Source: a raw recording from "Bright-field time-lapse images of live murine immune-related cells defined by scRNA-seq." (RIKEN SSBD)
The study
Single live mouse cells were filmed in bright field, then isolated by an automated cell picker and profiled by single-cell RNA sequencing, which gave each cell its type. One set covers three cell lines (T cell, leukemia, hematopoietic progenitor), apparently imaged as a mixture (inferred from the file name); the other covers primary blood CD4+ T, CD8+ T and B cells.

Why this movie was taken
It is one recording of many, made to pair a cell's label-free appearance over time with its sequenced type; it was not chosen for any event. This cell was assigned to the T cell line. No treatment, stimulus or control is recorded; medium, temperature and substrate are unknown. Greyscale transmitted light, one focal plane, Nikon Ti2-E, 20x objective; brightness is optical contrast and depends on focus, not a reporter. 30 frames, 1 min apart, 0 to 29 min. The field is a 32 x 32 µm crop, enlarged 4x (bicubic) to 0.08 µm per pixel, with fixed contrast and no averaging. The crop appears re-centred on the cell in each frame (inferred), so travel across the dish cannot be read.

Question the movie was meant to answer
What do the shape, outline and internal texture of this single live cell look like over 29 min, and do they change?

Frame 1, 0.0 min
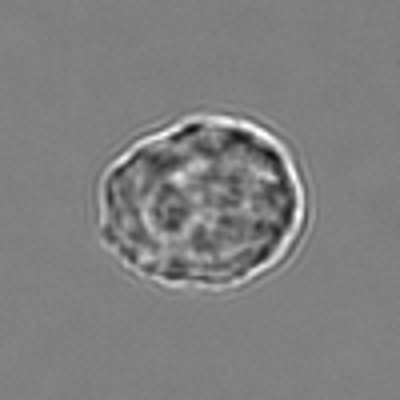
This is a single living cell from a mouse T cell line, and its form reflects a balance of forces. In T cells generally, a thin actomyosin cortex under the membrane holds the cell round against internal pressure, while local actin growth or cortical weakening pushes out ruffles or blebs. Inside, a large nucleus usually fills most of the volume, leaving a narrow cytoplasm with mitochondria and vesicles. The recording asks how much this architecture changes in 29 min without any recorded stimulus, so that appearance can be paired with the cell's sequenced type.

At the start the cell is intact and probably healthy: a continuous, sharply refracting edge encloses a textured interior, with no cluster of blebs or shrinkage to suggest apoptosis. It measures roughly 16 by 14 µm, well above a resting mouse lymphocyte (about 6–8 µm in other work), as expected of a growing, cycling line. The cell is slightly polarized, smoothly domed on one side and narrower, with a more uneven margin, on the other, so the cortex there may be less evenly tensed or ruffling. A curved boundary inside the narrower half could be part of the nuclear envelope, and the dark patches within it nucleoli or chromatin, but without a label a vacuole or overlying organelles remain possible. No furrow or condensed chromosome plate is evident, so interphase is most likely.

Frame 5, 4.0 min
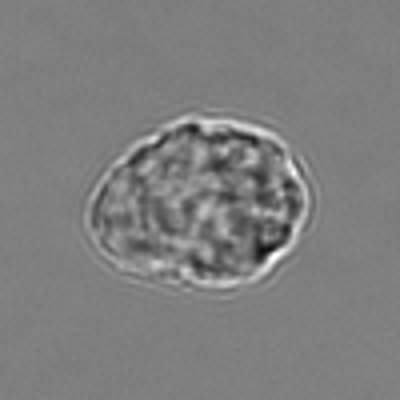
The cell is actively remodelling its surface, mainly at the narrower end, which suggests that the cortex is weaker or more protrusive there. That end is drawn in at 1 min and extends again by 2 min. At 3 min it carries a distinct pale lobe about 5 µm across, set off from the granular body by a refractile line. By 4 min the lobe is no longer separate and the end is a broad, smooth taper, leaving the cell about 17–18 µm long.

The lobe is probably a bleb: pressure pushes cytoplasm out where membrane detaches or the cortex gives way, and the line may be the old cortex or the nuclear margin. In other cells, blebs fill within a minute and then rebuild actin beneath them; an actin-driven lobe is also possible. The opposite, domed edge has become less regular, so cortical activity is not confined to one end. Internal texture changes every minute, through organelle movement, rotation or focus. One lobe on an intact cell does not indicate apoptosis.

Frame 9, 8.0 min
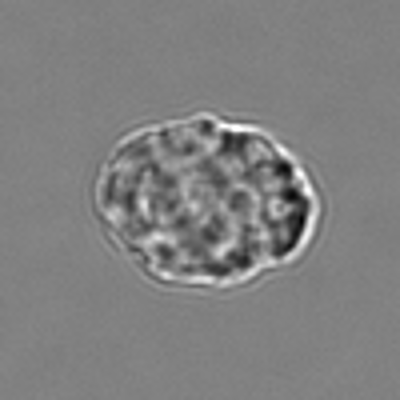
The cell keeps reshaping its surface, but the activity is no longer concentrated at the narrow end, so my earlier idea of one persistently weak cortical region is weakened. By 5 min the tapered end has shortened and the opposite end has pushed out an angular, pale shoulder. That shoulder is gone by 6 min. At 8 min a knob of 1–2 µm sits on the flank, and a notch sets off a broad cap at the formerly domed end. Local actin growth or brief cortical weakening could produce these changes; rolling of the cell could also move a bulge in or out of view.

The length falls from about 17.5 to 16 µm and recovers, with no progressive shrinkage or elongation. Inside, rounded outlines and dark spots sharpen at 7–8 min. Most may be nuclear margin, nucleoli or vesicles moving through focus, and do not persist clearly enough to identify. One small ring of about 1.5 µm close to the formerly domed end does keep its place from 7 to 8 min and is probably a vacuole or vesicle. The edge remains continuous, with neither a furrow nor widespread blebbing, so neither cytokinesis nor apoptosis is indicated.

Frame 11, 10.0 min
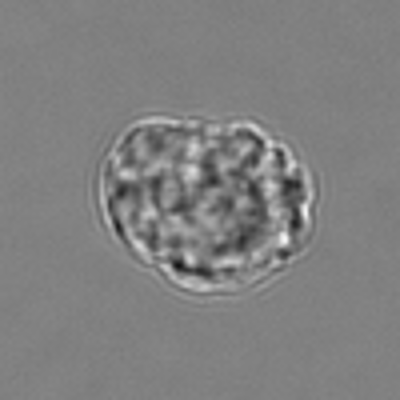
The cell changes shape twice in two minutes, so its cortex is being reorganised faster than the 1 min sampling can follow. At 9 min the flank knob and the notched broad cap are gone; the outline is angular, with nearly straight sides meeting at corners, and the former cap end narrows to a blunt tip about 3 µm wide. Straight sides suggest membrane and cortex held taut between protruding points. By 10 min the tip has been drawn in, the length has dropped from about 18.5 to 17 µm, and the margin is rounded and scalloped, with a shallow dent in one flank.

Several small lobes side by side fit brief ruffles or low blebs, probably from uneven actin growth and contraction, although rolling could contribute. At 10 min a paler rim lies outside a curved dark boundary, perhaps cytoplasm around the nucleus; the softer edge suggests a focus shift, so this remains tentative. The cell does not shrink progressively, and no division furrow forms.

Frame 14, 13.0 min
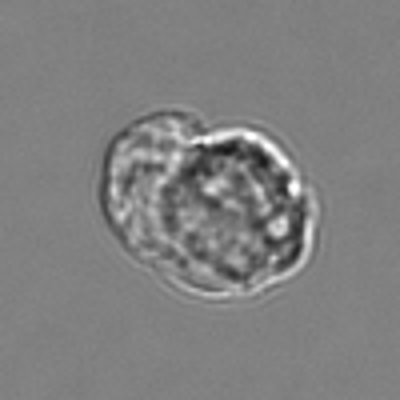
The cell gathers itself into two parts over these three minutes: a paler lobe at one end and a compact, rounded body. At 11 min the scalloped margin has smoothed and shallow indentations flank one end; by 12 min one has deepened into a notch beside a lobe about 7 µm wide. By 13 min the lobe is a broad cap partly wrapping a body roughly 11 µm across. The lobe develops over successive frames and is filled with granular texture, so it is unlikely to be a fresh, organelle-free bleb. Cortical contraction around the body, probably pushing cytoplasm into a softer or actin-driven protrusion, would fit. The rounded body probably holds the nucleus.

The lobe's edge is dark where the body's is bright, so it probably lies at another height, and rolling may exaggerate the division into parts. A round, ring-like structure of 1.5–2 µm near the opposite edge, clearest at 12–13 min, is probably a vacuole or large vesicle. It lies at the same end as the ring seen at 7–8 min, so it may be the same one, which would mean the cell has not turned end over end. The sharp notch is one-sided and no separated chromosomes are visible, so cytokinesis is not supported.

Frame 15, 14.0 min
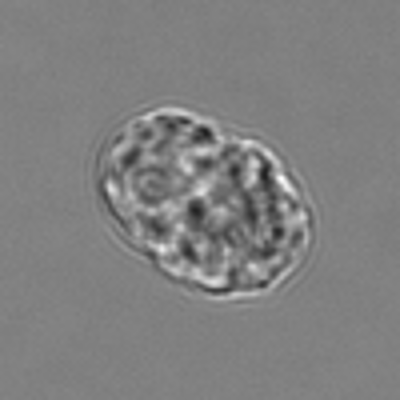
The cell's two-part form is relaxing into one continuous body. At 14 min the cap no longer visibly wraps the rounded body, and the bright line between them has gone, although total length stays near 18 µm. The notch persists but is shallower, facing a slight dent on the other flank. The cortex may have loosened around the body and let cytoplasm mix, or the cell may have rolled or settled: both halves now share a similar edge and contrast, so they probably lie at more similar heights.

The former lobe contains several dark granules of about 1–1.5 µm, which supports organelle-filled cytoplasm rather than an empty bleb. Concentric rings about 3–4 µm across within it could be a vesicle, a nucleolus or an out-of-focus particle. The vacuole-like ring at the opposite edge is no longer clear. With the inner boundary lost, my placement of the nucleus in the rounded body is less secure. The waist remains about 11 µm wide, so a division furrow is still unsupported.

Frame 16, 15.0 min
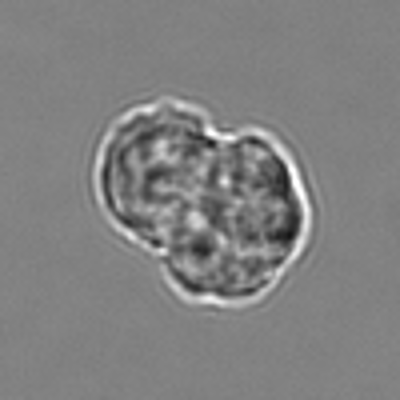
The cell regains its two-lobed form, with indentations now on both flanks, so the cortex is probably tensed around the waist while both ends bulge. The earlier notch is sharper and the slight dent opposite has become a distinct step. The waist is still about 10–11 µm across, hardly narrower than at 14 min, and length stays near 18 µm. The relaxation I described at 14 min was therefore brief, or partly a focus effect.

Opposed indentations make an early division furrow more plausible than the earlier one-sided notch did, but no separated chromosomes are visible. Continued narrowing would be needed; a passing contraction ring or rolling also fits. The smaller lobe carries a pale, scalloped margin with a small peak outside a curved dark line, probably a low bleb or ruffle.

The whole edge is now bright, indicating a different focal height, so the lost rings and granules need not mean organelle movement.

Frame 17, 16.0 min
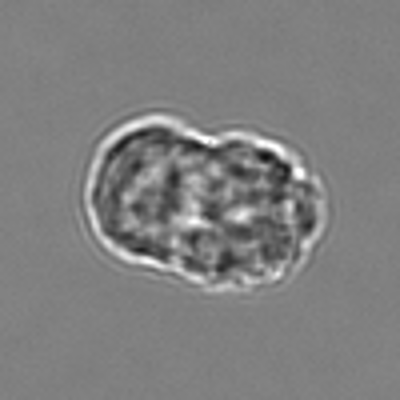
The cell loosens its waist and becomes longer and slimmer, while surface activity appears at the opposite end, so the cortex is probably tensing along the flanks and yielding in different places by the minute. In one minute it goes from about 18 by 14 µm to 18.5 by 12 µm with little change in projected area. The step on one flank has almost flattened and the notch opposite is shallower, while the waist remains about 10 µm wide. A division furrow would be expected to deepen, so this weakens the cytokinesis reading I left open at 15 min and favours a passing contraction or rolling.

The far end of the larger body now carries a low lobe about 6 µm wide and 2 µm high, behind a kink and a faint inner line. It is probably a bleb pushed out where the cortex yielded, though dark material inside means an actin-driven bulge is also possible. The neighbouring margin is scalloped, while the smaller lobe has lost its small peak and become smooth. The cell's long axis has also turned by about 20°, so rolling may contribute; the outline remains intact.

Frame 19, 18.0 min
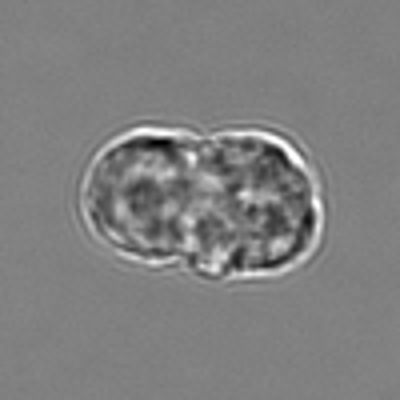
The cell stretches into its most elongated form so far and then settles into two nearly equal, rounded halves, while its surface activity moves from the far end to the waist. By 17 min it is about 20 µm long and two-thirds longer than wide; the terminal lobe and its inner line have gone, leaving a smooth taper. If the lobe was a bleb, its cortex probably rebuilt and drew it in within about a minute. The flank beside the waist then becomes uneven, and at 18 min it carries a knob about 3 µm wide and 1 µm high, probably a new bleb or ruffle. The knob's darker edge suggests a different height.

At 18 min the halves are about 11 µm across and the cell about 19 µm long, with a notch on each flank. This symmetry reopens the cytokinesis reading I downgraded at 16 min, and a paler band between the darker, granular halves fits it weakly. However, the waist remains near 10 µm, only about 1 µm narrower than the halves, no separated chromosomes are identifiable, and uneven cortical tension or rolling could still explain the form. Sustained narrowing would be the deciding evidence.

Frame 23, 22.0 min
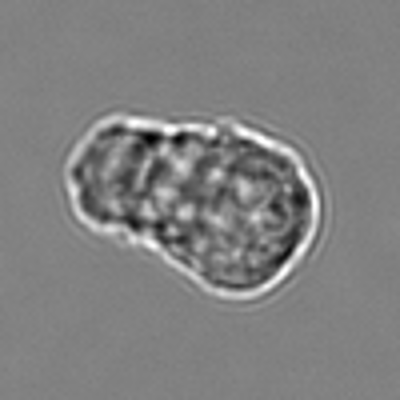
The cell stays stretched at about 20 µm long but loses its near-symmetric halves, becoming a broad body about 12–13 µm across with a narrower end of about 9 µm, so its cortex is probably shifting tension rather than closing a fixed ring. At 19 min the waist knob has largely flattened and a new bump, about 3 µm wide, rises on the opposite flank. By 20 min one notch is nearly gone; at 21 min a step forms on that flank, but nearer the narrow end and not opposite the remaining notch. By 22 min that notch has mostly filled.

The waist stays about 10 µm wide until it disappears into the taper, without the sustained narrowing needed for cytokinesis, so the reading I reopened at 18 min is weakened again. A pear-like, polarized form fits better, perhaps with the nucleus in the broad part. The long axis turns by only about 15° over these minutes, so the cell is not tumbling, although rolling about that axis may contribute. A dim-edged bump beside the notch at 21 min has nearly gone a minute later, consistent with a brief bleb or ruffle. A pale line inside the narrow end could be a membrane fold or organelle boundary.

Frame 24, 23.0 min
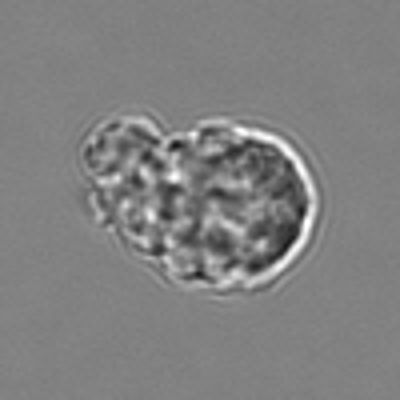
The cell's cortex now yields at several places at once across its narrower half, while the opposite end stays smoothly rounded. In one minute the blunt narrow end has given way to a lobe about 6 µm wide behind a sharp one-sided notch. Smaller bulges of about 2–3 µm follow around the end and along the adjoining flank, and another low bulge lies beyond the notch. Uneven contraction, with cytoplasm pushed through weaker cortex, would explain this cluster of blebs; actin-driven ruffles are also possible. T cells depleted of an actin nucleator make blebs of about 3 µm (PMC7028084), close to the smaller bulges. The main lobe is larger and contains dark granules, so it is probably cytoplasm carrying organelles and not a fresh, empty bleb.

The lobed edge is dimmer than the domed edge, so it probably lies at another height, and rolling may have exposed some bulges. The cell has shortened by about 1 µm while the broad body kept its width, so the change is mainly at the lobed end. Multiple blebs make early apoptosis worth considering, but one frame cannot show it. The unequal, many-lobed form further weakens cytokinesis.

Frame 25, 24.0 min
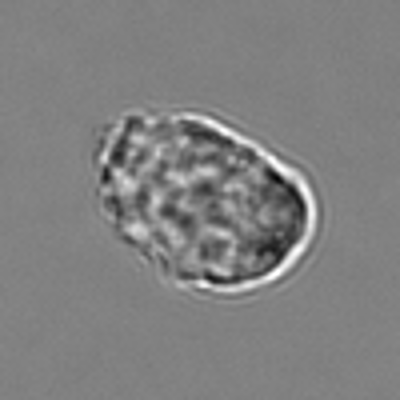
The cell draws its lobes back into a single ovoid within a minute, so its cortex probably regained tension over the whole narrower half. The 6 µm lobe and its notch are gone, and the flank they occupied is now smooth and almost straight. The organelle-filled cytoplasm of the lobe has probably flowed back into the body, although rolling could hide some of the lobe. Such rapid recovery, with an intact edge and a length still near 17–18 µm, weakens the early apoptosis I raised at 23 min; losing the notch also counts against cytokinesis.

The surface remains polarized: the opposite end is smooth, while the formerly lobed end and one adjoining flank carry a dim, ragged fringe of about 1 µm. This may be small ruffles or remnants of blebs, although the edge probably lies at another height. A dark patch bordered by a pale line, about 2–3 µm across, keeps roughly its place in the broad half and could be a nucleolus or vacuole.

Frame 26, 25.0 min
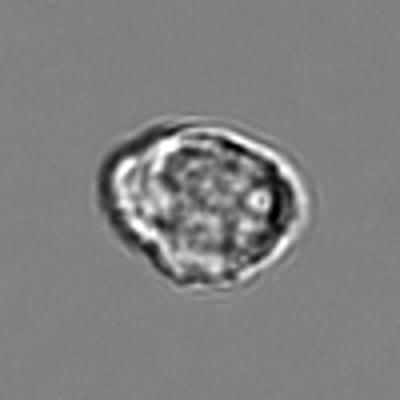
The cell appears shorter and rounder, probably because it has tilted as well as tightened its cortex. Length falls from about 18 to 16.5 µm while the width stays near 13–14 µm, and the projected area drops by about a tenth. At the same moment the two ends become optically opposite: the smooth end has a bright edge with a dark band inside, and the formerly ragged end a dark edge with a bright line inside. Such a reversal is expected if one end lies above and the other below focus, so a real loss of volume is not shown.

The ragged fringe has become a smoother rim. The bright line just inside it follows the dark edge and is probably part of the same focus effect. A second curved line, a few micrometres further in, may set off a cap of cytoplasm, but this is tentative. The single ovoid I described at 24 min may also partly have reflected focus.

Inside the dark band at the smooth end, a refractile ring about 2 µm across is probably a vacuole or large vesicle. It lies at the end where a similar ring was seen at 7–8 and 12–13 min, which suggests that this is still the same end of the cell. No division furrow or widespread blebbing is visible.

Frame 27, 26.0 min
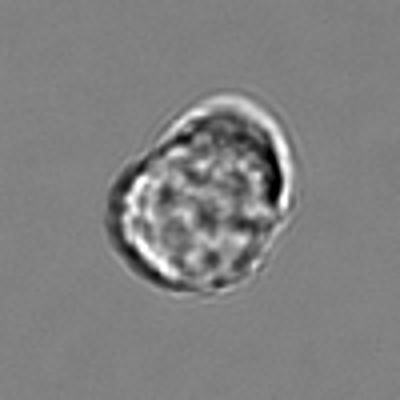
The cell turns while it pushes out a broad dome, so the new shape is partly the old one carried round and partly real deformation. The bright-edged end and the dark-edged end opposite it have moved together by about 20–25°, as expected if the whole cell turned in the plane of view while still tilted. The long axis has swung further, by roughly 65°, so the cortex has probably also relaxed or been pushed out at the bright-edged end while staying tensed at the sides. The dome is about 9–10 µm wide, with a shallow dent on one flank and a sharper step on the other. Dark granular texture fills much of it, which suggests organelle-bearing cytoplasm more than a fresh, empty bleb, although the dark band inside a bright edge also depends on focus.

The inner line that might have set off a cap at 25 min is gone, which means it was not a lasting boundary. The vacuole-like ring is no longer recognisable, having moved or left focus.

Length is about 17 µm, so the shortening at 25 min did not progress. The waist remains about 11–12 µm wide, and the outline is intact with no cluster of blebs, supporting neither cytokinesis nor apoptosis.

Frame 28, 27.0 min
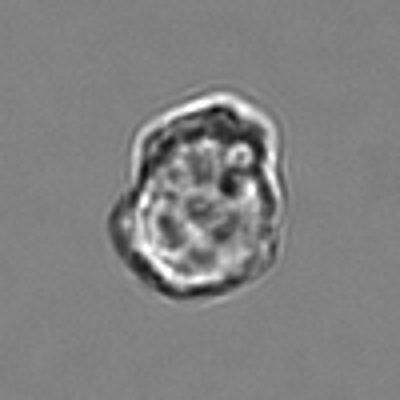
The cell keeps turning, by about 40° in one minute, while its cortex pulls the smooth dome into a taut, angular cap and yields at a new place on one flank. The bright-edged cap and the dark-edged end opposite have moved round together, so the turn involves the whole cell. The cap has broadened to about 11 µm, with nearly straight edges meeting at blunt corners, much like the taut outline at 9 min. The shallow dent beside it has become a sharp step, below which a dark-edged bulge about 5 µm long and 1.5–2 µm high stands out. It may be a bleb, although turning could have brought it into profile. The bright line inside it continues along the whole dark edge, so it is probably a focus effect and not a cortex left behind by the membrane.

That line helps outline an oval about 10 by 12 µm containing several dark patches. It could be the nucleus with nucleoli, but the focus effect makes this weak. A refractile ring about 2 µm across near the cap is probably the vacuole or vesicle seen at 25 min: it is again nearly 5 µm from the cell's centre and has moved round by about 50°, roughly in step with the edges.

Length stays near 16.5 µm and the outline is intact, so neither division nor apoptosis is supported.

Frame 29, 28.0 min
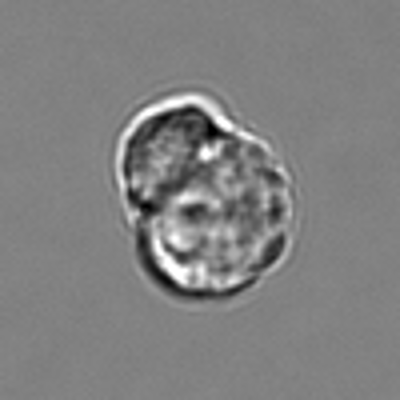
The cell gathers its broad cap into a rounded lobe about 7–8 µm wide on a body about 12–13 µm across, so its cortex is probably contracting around the base of the lobe while yielding at its tip. The cap's taut corners have given way to a smooth curve, bounded by a notch on either side. A dark band runs much of the way between the notches, as folded or tensed cortex might, although lobe and body may simply overlap at different heights. Granular texture within the lobe again favours organelle-bearing cytoplasm over a fresh, empty bleb. The bright-edged and dark-edged ends have moved round by a further 20–30°, so the whole cell is still turning and the lobe belongs to the end that carried the dome and cap.

The flank bulge of 27 min has mostly gone, consistent with a bleb drawn in within a minute, though turning could also hide it. The oval I proposed as the nucleus is no longer traceable as a whole, so that identification is weaker. The vacuole-like ring is not recognisable as a ring; a bright spot at the lobe's base could be the same body out of focus.

The neck is still about 9 µm wide, the parts are unequal and no separated chromosomes are visible. This resembles the transient lobes at 13–15 min more than cytokinesis.

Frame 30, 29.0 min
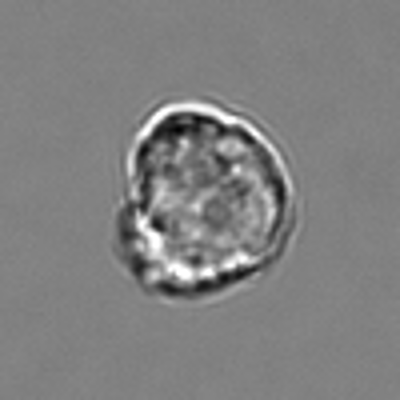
The cell takes its rounded lobe back into a single compact body, probably because the cortex around the lobe's base relaxed and its cytoplasm flowed back. Within a minute the dark band between the two parts has gone and one notch has shrunk to a faint kink. The bright-edged and dark-edged ends have kept their places, so the turning seen since 25 min has paused and does not explain the loss of the lobe, although rolling could still hide some of it. Losing the neck again argues against cytokinesis.

The cortex now seems to yield just beyond the other notch, where an uneven, dark-edged bulge about 7 µm long and 1.5–2 µm high stands out. A bleb or small cluster of ruffles would fit. The bright line inside it runs along the whole dark-edged end and probably reflects that end's height, not a boundary in the cell. A smooth grey disc about 2 µm across in the body could be a nucleolus or vesicle.

The cell ends at about 15–16 by 13–14 µm, close to its starting size. Over 29 min it has repeatedly reshaped its surface without completing division, shrinking progressively or visibly losing integrity, so its shape in any single frame is a poor guide to its lasting form.

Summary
This T-line cell behaves like a pressurised body held by a contractile actomyosin cortex. Where the cortex tightens, the cell is probably indented or rounded; where it yields or grows actin, lobes, blebs or ruffles emerge. That mechanism comes from other work; this movie shows only the shapes.

The cell began as a slightly polarized ovoid of about 16 by 14 µm. It put out a pale lobe at 3 min that merged by 4 min, became angular at 9 min and scalloped at 10 min. From 11 to 13 min a granule-filled lobe formed beside a rounded body. From 16 to 22 min the cell was stretched, about 18.5–20 µm long and up to two-thirds longer than wide. A shallow waist came and went from 14 min, giving near-equal halves at 18 min, but stayed about 10 µm wide and was mostly lost by 22 min. Several bulges appeared at 23 min and were gone at 24 min. At 25 min the cell was compact and apparently tilted, with one end above and one below focus; it then turned in plane by about 75–80° by 28 min. It formed another lobe by 28 min and took it back at 29 min. It neither divided nor visibly deteriorated.

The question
The movie answers the question clearly for outline and partly for shape and texture. The outline is continuous throughout but changes nearly every minute: ovoid at 0 min, lobed at 13 min, two-lobed at 18 min, pear-shaped at 22 min, compact at 25 min, and rounded with a flank bulge at 29 min. Length rises from about 16 µm to about 20 µm at 17–22 min and falls back to about 16 µm from 25 min, so there is one sustained but reversible elongation. The interior stays granular. A small ring, probably a vacuole or vesicle, recurs at one end (7–8, 12–13 and 25 min) and near the cap at 27 min; otherwise the pattern changes with focus and rotation, so the nucleus and other organelles cannot be followed reliably. One focal plane cannot fully separate true deformation from rolling. One cell cannot show what is typical: another cell of this line stayed nearly round for its whole recording.

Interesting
1. Waist without division. The near-symmetric notches at 18 min resemble early cytokinesis but made the waist only about 1 µm narrower than the halves, and then relaxed. This could be a passing cortical contraction, or rolling; failed division is less likely. I am fairly sure division was not completed, but unsure of the cause. A DNA dye with myosin and membrane labels, imaged in three dimensions, would decide.

2. Organelle-bearing lobes. The lobes at 13, 23 and 28 min contain granules, so cytoplasm may flow into them and back, unlike a fresh bleb. They are also 6 µm or more wide, whereas blebs in T cells depleted of the actin regulator Arp3 average about 3 µm and grow and retract within about a minute (PMC7028084). Confidence is moderate, because overlap at different heights could mimic this. Mitochondrial and actin labels at 1–5 s intervals, with and without myosin inhibition, would test it.

3. Roving surface activity on a fairly steady axis. Protrusions appear at either end, the waist and the flanks, with no site active throughout. Yet the long axis stayed within about 35° of one direction until 25 min, and the ring recurred at the same end, so the cell was probably not tumbling before its late turn. It may therefore keep a lasting orientation while protrusion sites change. Confidence is low to moderate, since rolling about the long axis would go unseen and the ring may not be one structure. Tracking a surface landmark in three dimensions, on adhesive and non-adhesive substrates, would test this.

